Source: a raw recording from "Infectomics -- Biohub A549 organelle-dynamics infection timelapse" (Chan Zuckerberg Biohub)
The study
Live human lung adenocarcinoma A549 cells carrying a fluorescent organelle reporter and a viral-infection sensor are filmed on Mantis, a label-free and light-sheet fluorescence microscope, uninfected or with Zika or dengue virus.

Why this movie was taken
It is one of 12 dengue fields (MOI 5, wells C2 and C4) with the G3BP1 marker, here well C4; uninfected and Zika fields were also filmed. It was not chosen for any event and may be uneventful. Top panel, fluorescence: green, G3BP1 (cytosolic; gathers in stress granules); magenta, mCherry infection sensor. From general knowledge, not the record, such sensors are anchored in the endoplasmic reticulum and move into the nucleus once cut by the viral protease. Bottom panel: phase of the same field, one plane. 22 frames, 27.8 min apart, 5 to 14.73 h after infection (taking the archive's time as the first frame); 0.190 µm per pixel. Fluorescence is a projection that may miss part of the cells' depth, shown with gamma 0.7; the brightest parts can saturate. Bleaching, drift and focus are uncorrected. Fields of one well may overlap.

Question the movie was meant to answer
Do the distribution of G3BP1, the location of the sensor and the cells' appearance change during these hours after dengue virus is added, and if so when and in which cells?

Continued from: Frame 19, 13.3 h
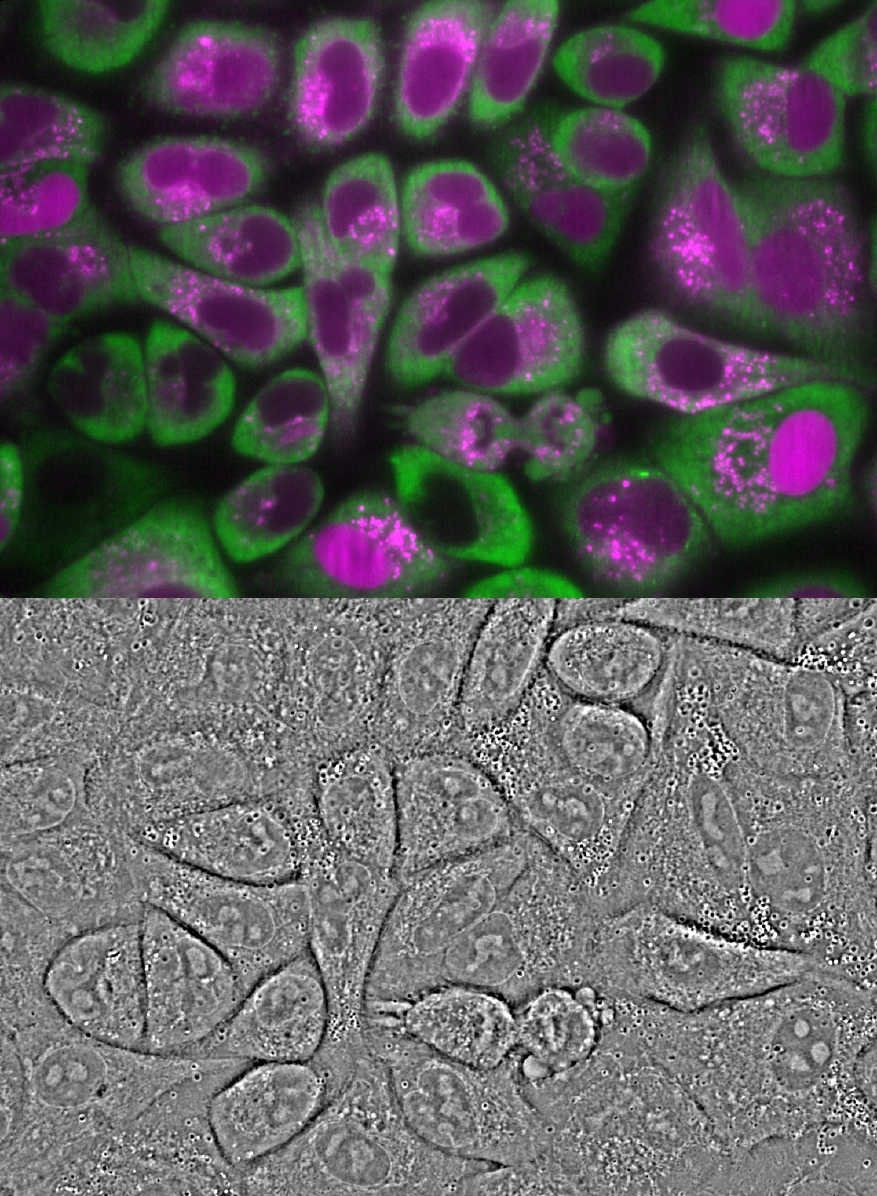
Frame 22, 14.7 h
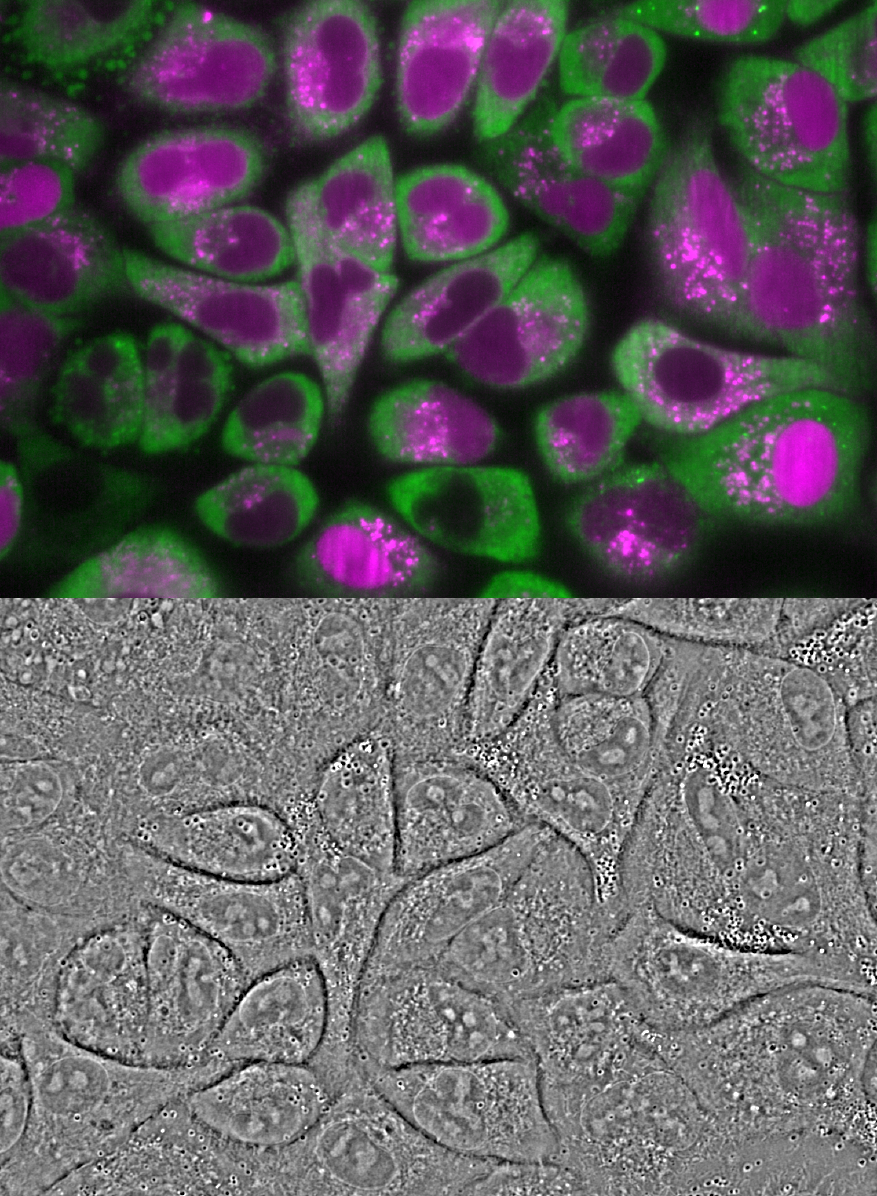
A stress response appears in the cell with the strongest sensor signal. The large lower-right cell, whose nuclear mCherry is now about seven times its 5 h level, holds G3BP1 smoothly at 13.8 h, gathers it into about 30 small foci across its cytoplasm at 14.3 h, and has only about 10 left at 14.7 h. The top-edge cell, also sensor-rich, forms several brighter foci at 14.3 h and keeps them. Both are probably stress granules from stalled translation, and in the first they are already dispersing; in another human line dengue induced only sporadic, oscillating granules [PMC5225315]. Other sensor-rich cells, including the bright lower-edge one, keep G3BP1 diffuse, and a lower-edge cell with dim nuclear sensor keeps its longer-lived foci.

The central cell has finished dividing: by 13.8 h both daughters have nuclei that exclude G3BP1, and by 14.7 h they have spread. Their nuclear mCherry is about twice the mother's, which smaller nuclei or new cleavage could explain.

The upper-right cell and its two large neighbours have also brightened, so a growing subset probably contains active protease. The upper-left cell blebs again, and peripheral bumps on the left-hand pair are more likely blebs than granules.

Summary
Dengue's protease, made at the endoplasmic reticulum, would cut a sensor of this type and send mCherry to the nucleus, while stalled translation would gather G3BP1 into granules. Both contests played out in a dividing population. At least eight mitoses finished between 5.9 and 13.8 h, most taking roughly an hour or less, with G3BP1 entering the nuclear space and daughters rebuilding mCherry-containing nuclei.

Against that background, a subset of established cells raises its nuclear mCherry. In the large lower-right cell, which never divides, the rise is under way by about 8 h, threefold by 9.2 h and about sevenfold by 14.7 h. The top-edge cell rises about fivefold and a lower-edge cell about threefold; the upper-right cell and its two large neighbours brighten after about 12 h. Some nearby nuclei hardly change. This fits asynchronous protease activity. G3BP1 stayed diffuse in most cells, but two sensor-rich cells formed foci at 14.3 h, and in the lower-right one most had gone by 14.7 h.

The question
Largely answered. The sensor's location changes in a subset of cells, from about 8 h in the lower-right cell and in more by 11.9 to 14.7 h (compare 5.0, 9.2, 11.9 and 14.7 h). Nuclei sampled in three uninfected fields change by less than 1.4-fold, whereas other fields of this infected well contain comparable rises, so infection is the likely cause of the large rises; the late, smaller ones are less secure. No viral stain confirms it cell by cell. G3BP1 changes late and briefly: foci appear at 14.3 h in two sensor-rich cells, while small, longer-lived foci in a lower-edge cell with dim nuclear sensor show that foci alone do not mark infection. Changes in shape come mainly from mitosis, spreading and blebbing; phase shows no obvious damage in sensor-rich cells.

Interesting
1. Granules in the cell with the brightest sensor are short-lived: about 30 foci at 14.3 h, about 10 at 14.7 h. A neighbouring infected field also has a cell whose foci come and go, and sporadic oscillating granules are reported in dengue-infected Huh7 cells, where infection also dampens arsenite-induced granules [PMC5225315]. The foci are clear, their viral cause likely but unproven. Imaging every few minutes with a late viral RNA stain would test whether granules pulse in infected cells.

2. A left-edge cell whose nuclear mCherry had tripled by 9.2 h divided by about 10.1 h, and a daughter stayed rich at 14.7 h. If the sensor reports infection, early protease activity permits mitosis and daughters inherit the cleaved product. I am fairly sure of the division and the rise, less of infection. Lineage tracking with a protease inhibitor and endpoint dengue staining would test it.

3. The upper-left cell blebs repeatedly (6.4, 14.7 h) with smooth phases between (9.2, 11.9 h) while keeping its G3BP1. Phase shows the blebs vanish too, so I am fairly sure the blebbing is reversible; unstable actomyosin contractility is a guess. It starts from a rounded state at 5.0 h, so prolonged respreading after mitosis is possible. A ROCK inhibitor, a death dye and faster imaging, also in uninfected cells, would test it.

